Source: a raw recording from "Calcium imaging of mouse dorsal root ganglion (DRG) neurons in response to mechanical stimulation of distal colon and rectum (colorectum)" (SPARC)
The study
The authors image mouse dorsal root ganglia (DRGs) ex vivo, still connected to the distal colon and rectum, to learn which sensory neurons respond to mechanical stimuli (distension, mucosal shear) and to chemicals applied to the gut, and in which ganglia they lie.

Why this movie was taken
It is one of many recordings across ganglia, focal layers (probably "Lyr" in file names) and stimuli, not chosen for its content. It shows the L6 DRG of a male mouse, 25.8 weeks, zymosan group (not explained further). VGLUT2 sensory neurons express GCaMP6f (brighter when calcium rises); widefield. The stimulus, read from the file name, is fluid flow along the colorectal lining; onset times are not recorded. Only a small share of a ganglion's neurons serve the colon. Top: fluorescence as deposited, reduced in size. Bottom: same field, aligned, each spot's rise over baseline relative to its surroundings (black none, white 8%), lightly smoothed; it hides field-wide changes, and focus shifts, movement or debris can light it up; rings or crescents are probably dust. 175 frames, one in 12 kept, over about 35 s (timed from other recordings), so brief events can be missed. Scale unknown.

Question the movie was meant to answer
Do any neurons in this ganglion change calcium during the recording, and if so which, when and for how long?

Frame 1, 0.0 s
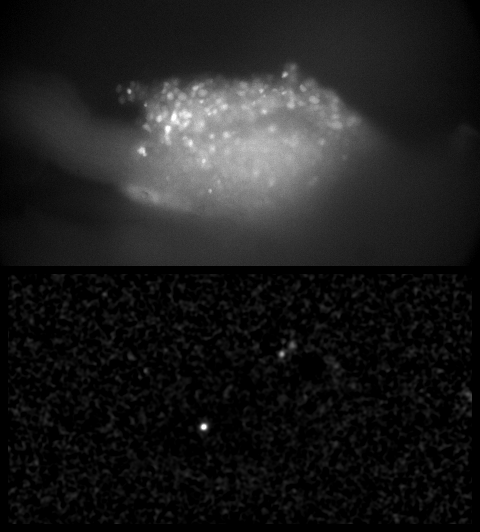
This L6 ganglion holds the cell bodies of sensory neurons. Each sends one axon branch to the periphery, some to the colon and rectum, and one toward the spinal cord. The round bright profiles crowded along one margin are VGLUT2 neuron somata carrying GCaMP6f, while the paler strand leaving one end is probably nerve or root. Flow along the colorectal lining should deform mechanosensitive endings, opening cation channels and firing spikes. When spikes reach the soma, calcium enters through voltage-gated channels and GCaMP6f brightens, then fades over a second or so as calcium is cleared. Since few of these neurons serve the colon, most should stay quiet, and steady brightness mainly reflects reporter level, resting calcium and focus.

The ganglion is largely at rest, but one neuron in its middle part, away from the crowded margin, already stands well above its baseline. The compact signal coincides with a visible soma, so calcium is probably raised there, through ongoing firing, flow already under way or a spontaneous discharge; without an onset time these cannot be separated. Two weaker neighbouring spots near the cell-rich margin may be mildly active neurons, but slight movement at that edge could produce them too.

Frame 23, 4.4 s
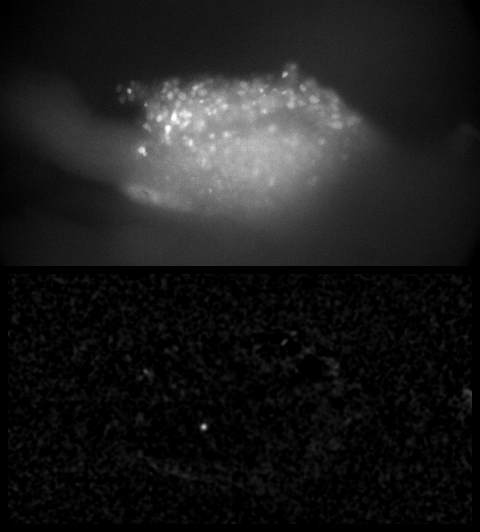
The active mid-ganglion neuron is now clearing its calcium. Its soma holds a true plateau until about 2.8 s, flat in the raw fluorescence too, where nothing saturates, then has lost roughly half of its excess by 4.4 s. A signal this long outlasts the GCaMP6f transient expected from one spike, so the neuron probably fired repeatedly until near 2.8 s, after which membrane pumps, endoplasmic reticulum and mitochondria outpaced entry. Its rise preceded the recording, so neither the full duration nor a cause can be established.

The two weaker spots near the cell-rich margin also look like neurons recovering from earlier firing. One decays smoothly at a fixed place with a time constant of about 0.8 s, as GCaMP6f should after a short burst, and the other declines over several seconds. The ganglion barely moves before about 4 s, so movement does not explain them. In the raw fluorescence a very small soma near the margin opposite the cell-rich one, and another at the end opposite the pale strand, dim as well, so several cells were probably active before the recording began. No neuron shows a convincing new rise, so the rest of the sampled population stays quiet.

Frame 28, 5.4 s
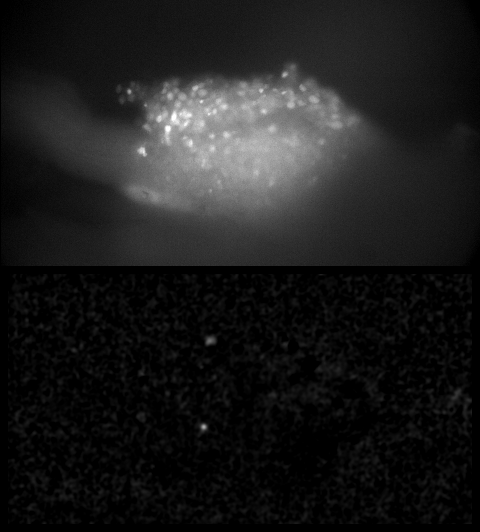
A neuron at the cell-rich margin probably starts to fire between 5.2 and 5.4 s. Its spot brightens by about 7% relative to its surroundings in the raw fluorescence within one sampled step of 0.2 s, a speed that suits voltage-gated calcium entry during a spike or short train. It lies at the tissue edge, but the ganglion shifts by far less than a soma's width, too little to produce a change of this size there.

The ganglion meanwhile begins to tremble slightly from about 4.2 s, and the whole field dims by about 2% at 5.4 s, in the same step as the new signal. Fluid starting to move through the attached gut could tug on the tissue in this way, so flow probably begins here, although nothing in the recording reports it directly.

The mid-ganglion neuron is still clearing calcium slowly. Its soma stays compact and above baseline, pausing briefly at about 5.2 s, as low-rate firing or slow release of calcium buffered in mitochondria and endoplasmic reticulum would allow. No other neuron shows a convincing rise.

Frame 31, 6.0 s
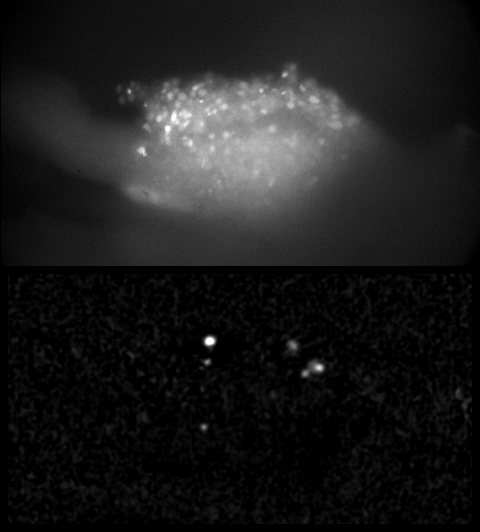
Several neurons are now taking up calcium almost together, the first sign of group activity in this ganglion. The neuron at the cell-rich margin brightens by about a third relative to its surroundings in the raw fluorescence by 6.0 s. A weaker spot just below it rises at 5.6 s, peaks at 5.8 s and is already falling slightly, as a spike or brief burst would look. Toward the other end of the margin, two more sites emerge by 5.6 s and strengthen through 6.0 s, with a third on the inner side of the brighter one by 5.8 s.

The climbs over several tenths of a second suit spike trains whose calcium entries add up. They begin within about half a second of the field-wide dimming at 5.4 s, which suggests a common drive, probably flow deforming several endings. At most of these sites tissue movement is far too small to explain the change. The brightest part of the cluster overlies sharp-edged bright somata and is the most open to it, but it brightens steadily while the tissue only trembles. The weakly bright site nearest the tip of the margin was still falling before 5.2 s, so this is probably a renewed response of a cell active earlier.

The mid-ganglion neuron keeps dimming, so it is not part of this response.

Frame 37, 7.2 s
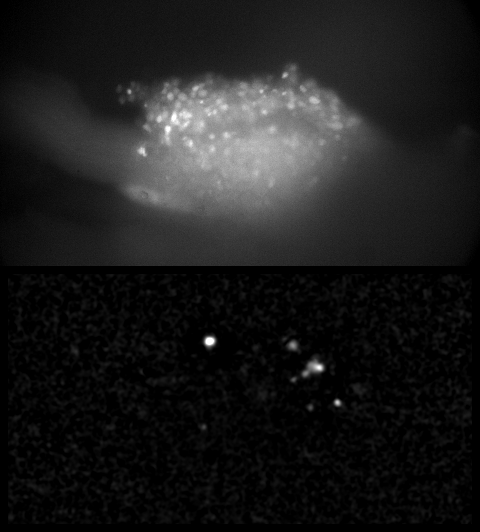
The flow-timed group grows as more neurons load calcium while those already active hold theirs. At the end opposite the pale strand, a small soma just inside the cell-rich margin climbs steadily to 7.2 s, by about 15% in the raw fluorescence. The map over baseline shows it only from about 6.2 to 6.4 s, but raw brightening is under way by about 5.8 s, so it joined nearly with the others and simply climbed more slowly. Two weaker sites nearby rise over the same second and stay faint. Slow climbs like these suit spikes that arrive steadily and add calcium faster than it is cleared.

The marginal neuron stays at the top of the scale and the cluster persists, which suits sustained firing. The spot below the marginal neuron fades by about 6.8 s, so it fired only briefly at onset.

The site on the cluster's inner side behaves differently: it peaks at about 6.0 to 6.2 s, decays over nearly a second, then jumps again at 7.2 s. Fast rises with slower decays suit separate spikes or short bursts. The mid-ganglion neuron is nearly back to baseline.

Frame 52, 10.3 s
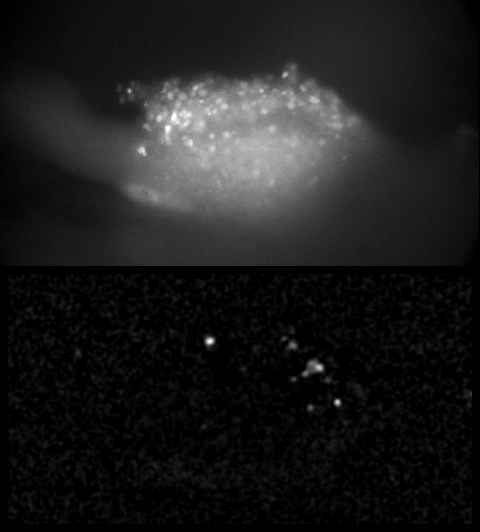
The responding neurons now show two firing styles: most hold a steady calcium plateau, while one fires discrete events. The small soma opposite the pale strand and its faint neighbour keep nearly the same level from 7.2 to 10.3 s. One spike's transient should fade within a second or two, so continued firing probably balances clearance there. On the inner side of the cluster, a soma-sized site jumps at 7.2, 8.4 and 9.7 s, each time by about 5% within 0.2 s and then decaying for about a second. That shape fits single spikes or very short bursts; in this kind of preparation one action potential usually lifts soma GCaMP6f by more than 3%, with recovery in 1 to 2 s (PMC6513768). The neighbouring core does not jump with it, so movement is unlikely.

A further site, between the cluster and the small soma, brightens from about 9.1 s, peaks at about 9.9 to 10.1 s and is already weakening. This is probably a brief firing episode in another neuron.

The marginal neuron stays at the top of the scale until about 9.9 s, although the raw fluorescence already sags from about 8 s, and is dimmer by 10.3 s. Its firing has probably slowed, an adaptation the small soma does not share. The mid-ganglion neuron is close to background by about 8.9 s.

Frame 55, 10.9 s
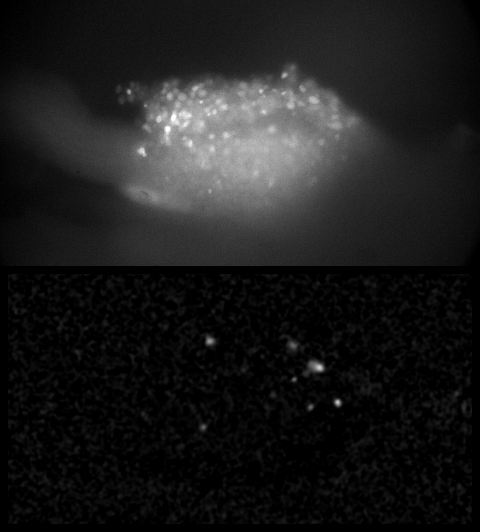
The ganglion's activity is diverging, as some neurons clear calcium while two others begin to take it up. The mid-ganglion neuron fires again: at exactly its earlier place it brightens from about 10.5 s, by some 4% in the raw fluorescence within 0.2 to 0.4 s, and holds to 10.9 s. A short spike burst fits, and it comes several seconds after the group response, so it follows its own timing.

A very small soma near the margin opposite the cell-rich one also starts to brighten at about 10.5 s and gains roughly 11% against its surroundings by 10.9 s. The map over baseline does not show it yet, because this cell had been dimming since the recording began and is climbing back from a low level.

The marginal neuron dims steadily from 10.3 to 10.9 s without moving, so pumps and internal stores now outpace entry. The site between the cluster and the small soma fades back by 10.9 s, as after a brief burst, and the lobe on the cluster's inner side is still decaying from its 9.7 s event. The small soma opposite the pale strand holds its calcium, so the decline is not shared by all responders.

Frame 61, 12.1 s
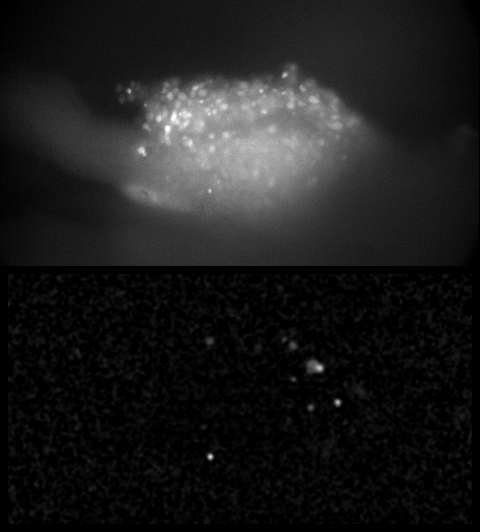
The very small soma near the margin opposite the cell-rich one, the late recruit, is loading calcium strongly while earlier responders clear theirs or hold it. Its raw fluorescence has climbed since about 10.5 s and is some 22% brighter against its surroundings by 12.1 s; the map over baseline shows it only from about 11.3 s. Its fixed position and graded climb argue against drifting debris or a tissue shift, so it is probably firing a train of spikes whose calcium entries add up. Starting about 5 s after the group, it may have a higher threshold, receive flow later, or fire spontaneously.

The mid-ganglion neuron fades almost to background by 12.1 s, so its second episode lasted about 1.5 s, as a short spike burst would. The marginal neuron keeps dimming in place, consistent with calcium clearance after firing slowed. The lobe on the cluster's inner side falls silent after its run of spike-like events. The small soma opposite the pale strand, its neighbour and the cluster's core largely hold, so activity there probably continues.

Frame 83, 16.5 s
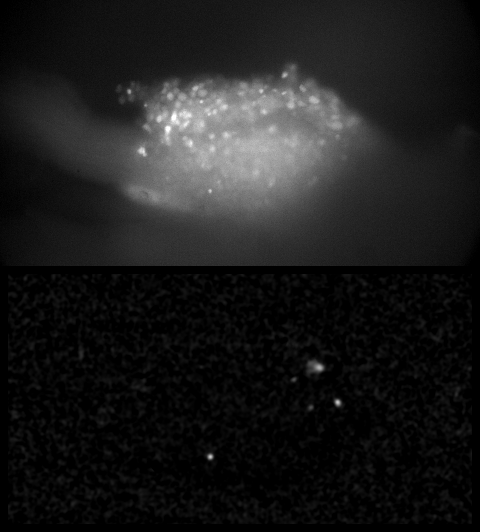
The ganglion moves into a mixed phase, with some neurons clearing calcium, others holding it, and spike-like events appearing between them. The late recruit opposite the cell-rich margin stays high until about 14.1 s, dips, recovers partly at about 16.1 s and dims again by 16.5 s, so its firing has probably become slower and less regular. The marginal neuron sinks close to background by about 14.3 s, completing its fixed-position recovery.

The lobe on the inner side of the cluster fires twice after a pause of some 3 s: it jumps at about 13.1 s, decays, jumps again at 14.3 s and is almost gone by 15.7 s. Each rise takes about 0.2 s and the adjacent core barely changes, so separate spikes or brief bursts in one neuron fit better than movement. The mid-ganglion neuron also returns at its own place from about 14.1 s, peaks near 14.9 s and fades by 16.5 s, a third episode of intermittent firing.

The small soma opposite the pale strand still holds its calcium after more than 10 s, as do its faint neighbour and the weak spot on the inner side of the cluster. The late recruit has the smallest profile of the active sites, so it could be a small-diameter neuron or something other than a whole cell.

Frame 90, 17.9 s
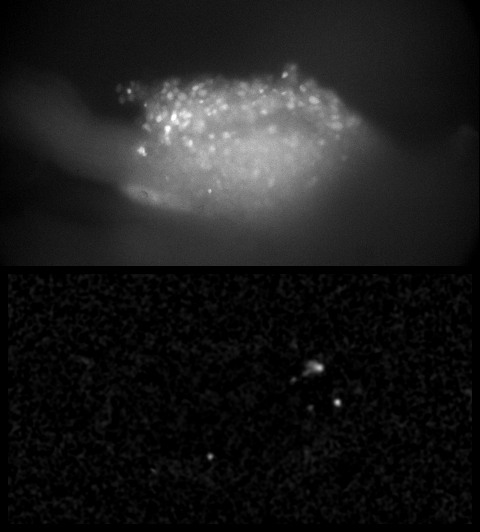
The ganglion recruits no new region, but the lobe beside the cluster fires again while the late recruit clears its calcium. On the cluster's inner side, the lobe is quiet at 16.9 s, clear by 17.3 s, and weakens from about 17.7 s. It lies where the paired events at 13.1 and 14.3 s appeared, about 3 s after the last, so the same neuron is firing at irregular intervals. A rise within about 0.4 s and a slower fall suit brief calcium entry followed by clearance. The adjacent core barely changes, which argues against a shift of the whole cluster.

The late recruit opposite the cell-rich margin keeps dimming in place, in the raw fluorescence too, and is still above baseline some 7 s after its onset. Its firing has probably slowed or stopped. The small soma opposite the pale strand and its faint neighbour hold, so calcium there is still sustained and not clearing in step with the late recruit.

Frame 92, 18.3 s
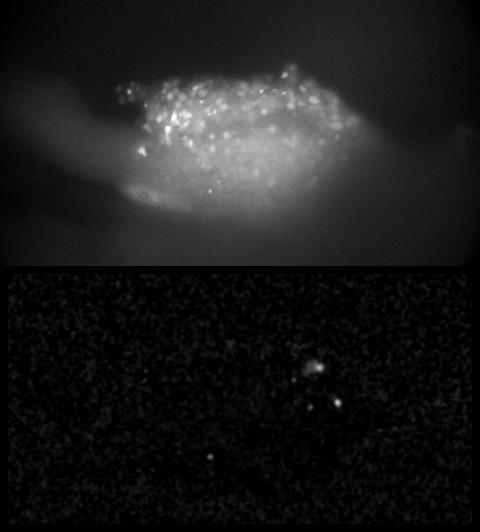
The ganglion recruits no clear new neuron in this short interval, and its main change is continued calcium clearance. The lobe on the cluster's inner side, already weakening at 17.9 s, shrinks further and has nearly merged into the cluster's diffuse glow by 18.3 s, while the brighter core largely persists. A fade over several tenths of a second fits recovery from a short spike burst, as pumps and internal stores remove calcium once entry slows. The late recruit opposite the cell-rich margin also dims a little further but remains above baseline.

The small soma opposite the pale strand and its faint neighbour still hold, so their calcium remains sustained, probably through ongoing firing or slow buffering. That soma looks slightly elongated at 18.3 s, but the raw fluorescence softens there in the same step, so a small movement or focus change explains its new shape better than altered activity, and could also contribute to the slight dimming elsewhere.

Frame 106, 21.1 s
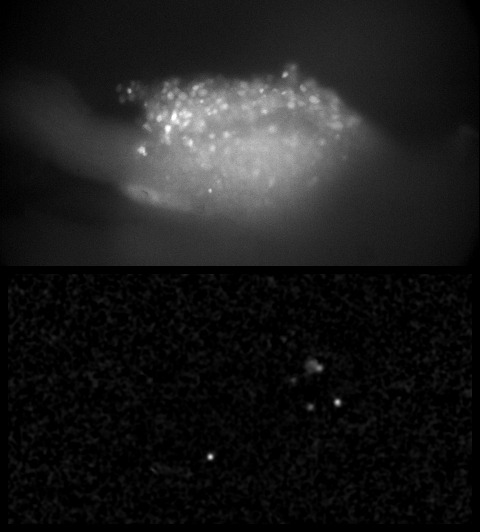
The late recruit opposite the cell-rich margin is taking up calcium again before clearing its first load. Its soma reaches its lowest level at about 19.3 s, turns upward by 19.7 s and climbs to a bright, compact signal at 20.7 to 21.1 s. A graded second rise at the same place suits a new spike train and argues against one long, slow decay. Sharpness across the ganglion hardly changes, so refocusing is an unlikely cause. Whether flow or intrinsic firing drives it cannot be told.

The lobe on the cluster's inner side also jumps at about 19.5 s and fades by 20.7 s, about 2 s after its last event. Its separate events now come at intervals of roughly 2 to 3 s, slower than the 1.2 to 1.3 s spacing at the start of the response, so its firing has probably adapted. The field's brightness still pulses every 1.5 to 2 s, as pulsing flow might make it do, but the lobe does not fire on every pulse. The cluster's core dims meanwhile, so its calcium is probably clearing. The small soma opposite the pale strand and its faint neighbour largely hold theirs.

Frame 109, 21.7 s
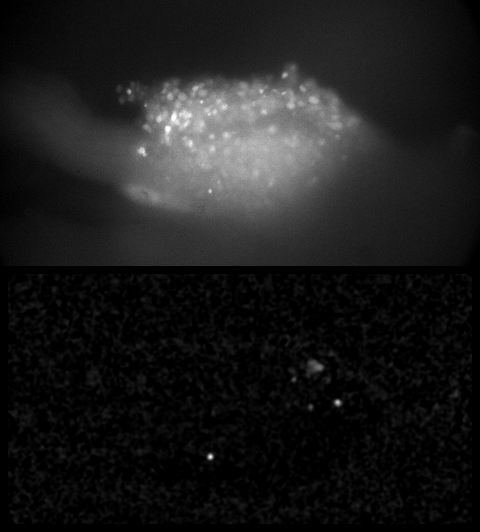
The ganglion largely holds its existing pattern, with one site beginning to return. The late recruit opposite the cell-rich margin keeps its calcium near the peak of its second rise. This plateau of about 1 s suits continued spiking that balances clearance, although slow removal after a burst would look similar over so short an interval. The small soma opposite the pale strand also holds, now some 16 s after its onset, while its faint neighbour changes little.

The cluster's core stays modestly raised, and the weak soma-sized spot on its interior side persists. Between the cluster and the small soma, the site that was briefly active at about 10 s lifts faintly from 21.3 s, so that neuron may be starting to fire again, though the change is still close to background. Other faint flecks around the cluster have no fixed, soma-like profile, and slight movement explains those better than several neurons starting to fire together.

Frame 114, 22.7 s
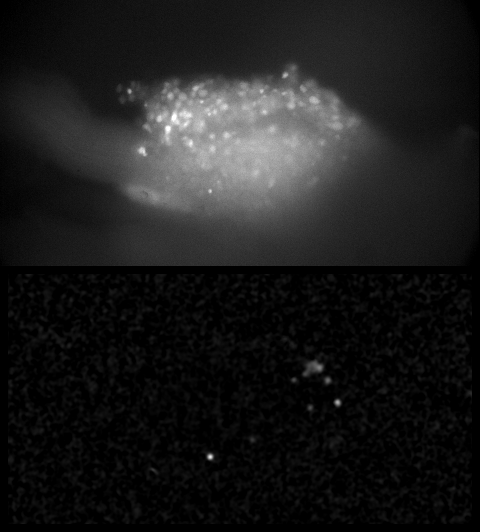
A neuron between the cluster and the small soma opposite the pale strand is firing again, and so is the intermittent one beside it. The first, briefly active at about 10 s, is barely above background at 21.7 s, becomes visible by 22.1 to 22.3 s and climbs to 22.7 s, by about 4% in the raw fluorescence. This graded rise at a fixed place suits spikes adding calcium faster than it is cleared. The neighbouring small soma barely changes, so a local focus change is unlikely.

The lobe on the cluster's inner side jumps at about 22.1 s and is already decaying by 22.7 s. This event, some 2.6 s after the last, has the same fast rise and slower fall as the earlier ones, so it probably reflects one or a few spikes in the same neuron, driven intrinsically or by the flow.

The late recruit and the small soma hold their calcium, so their activity probably continues. A very faint spot deeper in the ganglion at 22.7 s is too brief to judge.

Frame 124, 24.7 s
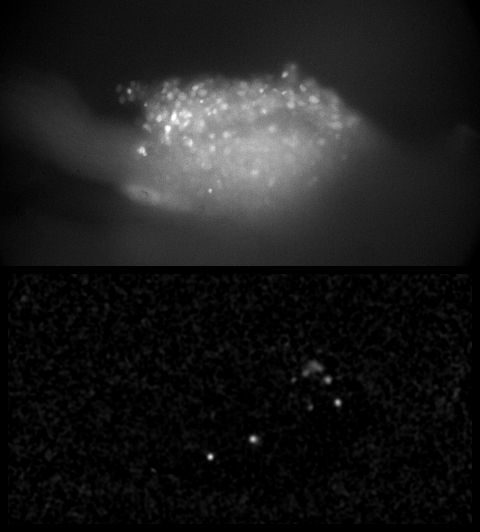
A neuron deep in the ganglion is now taking up calcium strongly. The spot I called too brief to judge at 22.7 s strengthens through 23.1 and 23.3 s, is bright and compact by 23.7 s and stays high to 24.7 s, when its soma also stands out better in the raw fluorescence. A climb over about a second at a fixed place suits a spike train whose calcium entries add up. It lies many soma widths from the mid-ganglion neuron active at the start, so it is a different cell. Its onset, without a wave of recruitment elsewhere, gives no clear sign of a shared new drive.

The lobe on the cluster's inner side fades by 23.3 s, jumps again at about 24.1 s and weakens by 24.7 s. This event, 2 s after the last, adds to its run of separate spikes or short bursts with clearance between them.

The recruit beside the cluster holds for about 2 s, making sustained firing more likely than flicker. The late recruit and the small soma also keep their calcium raised.

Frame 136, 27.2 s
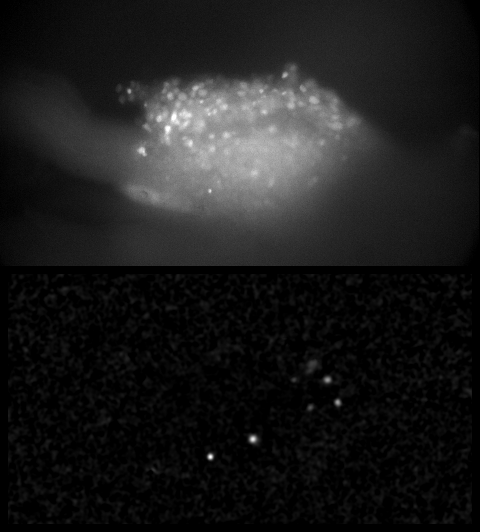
The deep neuron keeps its calcium high after its climb, so this looks like a sustained response rather than a single burst. Its soma reaches a slightly higher level by about 25.1 to 25.9 s and holds it to 27.2 s, over 3 s after it became bright. Since one spike's transient should have faded, continued firing probably balances clearance, though slow calcium buffering could help.

The cluster is meanwhile losing calcium: its diffuse core dims gradually, and the lobe on its inner side fades by about 25.5 to 25.9 s without clearly returning. That gap, about 3 s since the last onset, is still within its irregular range, so it may only be pausing. The recruit beside the cluster holds as the core dims, which supports its being a separate neuron.

The small soma opposite the pale strand dims modestly until about 25.9 s, then steadies. The raw fluorescence also softens there, so a focus change may contribute. The late recruit holds, and no new neuron convincingly joins.

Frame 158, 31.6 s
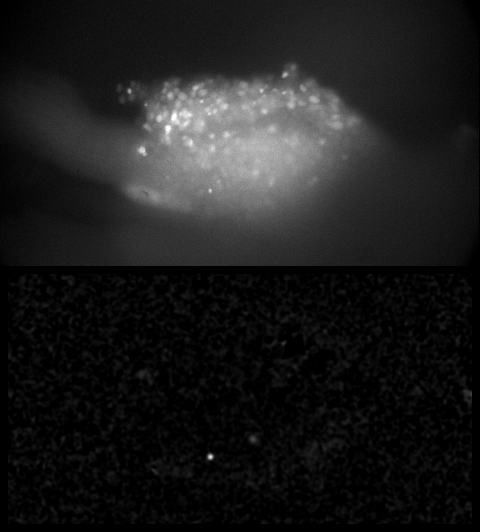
The neurons near the cell-rich margin that were still active, opposite the pale strand, stop firing together, probably because the flow stops. The recruit beside the cluster, the small soma and its faint neighbour all begin to fall at about 27.6 s and are near background by 28.8 s, with time constants of about 0.6 to 0.7 s, as expected when GCaMP6f releases calcium after spiking ends. The remaining glow of the cluster and the weak spot on its interior side go with them. In the same second the ganglion's steady trembling and the pulsing of field brightness give way to stillness, as if the fluid driving them had ceased. The tissue moves too little to remove these signals, and several sites settle slightly above their level before the response, so firing may have slowed rather than ceased. A plateau of some 20 s in the small soma, ended this abruptly, is best read as sustained firing.

The deep neuron keeps a different schedule. It holds until about 28.4 s, sags slowly to about 30.2 s, then falls in place to a faint remnant by 31.4 s, roughly 9 s after it first appeared. The late recruit stays raised throughout. Neither is switched off with the group, so their activity is not locked to the end of flow.

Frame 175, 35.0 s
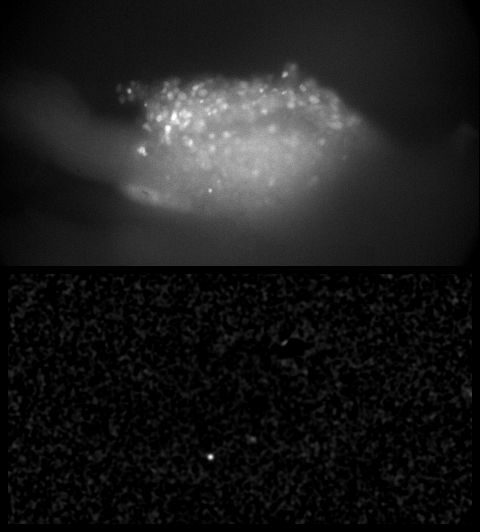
The deep neuron takes up calcium again before fully clearing its last load. Its soma turns upward in place just after 31.4 s, peaks at about 33.0 s well below its earlier level, then dims from about 34 s and is still slightly above baseline at 35.0 s. A rise and fall over some 3 s suits a short, weaker spike train followed by clearance, so its firing had paused rather than ended.

The late recruit ends the recording still high, about 24 s after its onset. Its earlier dip and second rise suit renewed firing, but so long a plateau in so small a profile could also include slow buffering.

The sustained sites near the cell-rich margin do not return, as expected if the drive that held them has ended. The lobe on the cluster's inner side may fire once more, with a weak, spike-like rise of about 3% at 34.6 s, but the ganglion also jolts slightly in these last seconds and edge-like flecks appear beside it, so this is uncertain. The deep neuron and late recruit keep firing, or keep their calcium, outside the group's shared window, so they are more probably spontaneously active than driven by flow.

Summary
Colorectal sensory endings turn gut deformation into spikes. When spikes reach the soma in this L6 ganglion, calcium enters, GCaMP6f brightens, and pumps and stores then clear it. About a dozen sites changed while most neurons stayed quiet. At 0 s a mid-ganglion neuron and several others were already raised and clearing. From 5.2 to 6.0 s about eight sites along the cell-rich margin rose almost together, just as the field dimmed and the ganglion began to tremble. They then diverged: one fired briefly, a marginal neuron adapted from about 10 s and recovered by about 14 s, a small soma and its neighbours held a plateau, and a lobe beside a cluster fired separate spike-like events. Another neuron joined at about 10 s and again from 21.3 s. The sites still raised fell together from about 27.6 to 28.8 s, as the trembling stopped. A late recruit opposite the cell-rich margin rose from 10.5 s, dipped, rose again from 19.7 s and was still high at 35.0 s. A deep neuron was active from about 22.5 to 31.4 s and weakly from 31.6 s on.

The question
Largely answered. Neurons do change calcium, and two patterns appear. The flow-timed group comprises the marginal neuron (5.2 to about 14 s), a spot below it (5.6 to 6.8 s), the small soma, its faint neighbour and a weak interior spot (about 5.8 to 28.8 s), the cluster's overlapping sites (5.4 to about 28 s, fading from 20 s), the lobe (ten events, 5.8 to 24.1 s) and the recruit beside the cluster (about 9 to 10.9 s and 21.3 to 28.8 s). The others follow their own timing: the mid-ganglion neuron (0 to about 9 s, 10.5 s, 14.1 to 16.5 s), the late recruit and the deep neuron. Flow timing is inferred, not recorded, but trembling or pulsing between about 5 and 28 s also marks three other flow recordings. In a neighbouring focal layer under flow, the small soma, its two weak neighbours, the recruit and the cluster rise and fall at nearly the same times. The brightest part of the cluster is the most open to movement artefact.

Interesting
1. Several flow responders probably also sense stretch. In distension recordings of the same ganglion, the small soma and its faint neighbour rise and fall with repeated steps, and the marginal neuron fires at the first step. Responding to both flow and distension defines muscular-mucosal afferents in this kind of preparation (PMC6513768), though flow may itself stretch the gut. Confidence is moderate. Test: flow with luminal pressure logged and clamped, and repeat trials.

2. The lobe reports near-unitary firing. Its ten events from 5.8 to 24.1 s each rise about 5% within 0.2 s, the size and speed expected of one or a few spikes, with spacing that lengthens from 1.2 to 1.3 s to about 2 to 3 s. They do not follow every pulse in field brightness. Confidence is moderate to high for discrete firing, low for adaptation as the cause of the slowing. Test: the full-rate recording, logged pump pulses and intracellular recording.

3. The late recruit, deep and mid-ganglion neurons may be spontaneously active. The mid-ganglion neuron also fires irregularly in a distension recording, and the late recruit, mid-ganglion and deep cells ignore the end of flow. Zymosan sensitisation could contribute, but they may not serve the colon at all. Confidence is moderate for flow independence, low for the cause. Test: no-stimulus recordings, vehicle-treated mice and retrograde tracing from the colon.

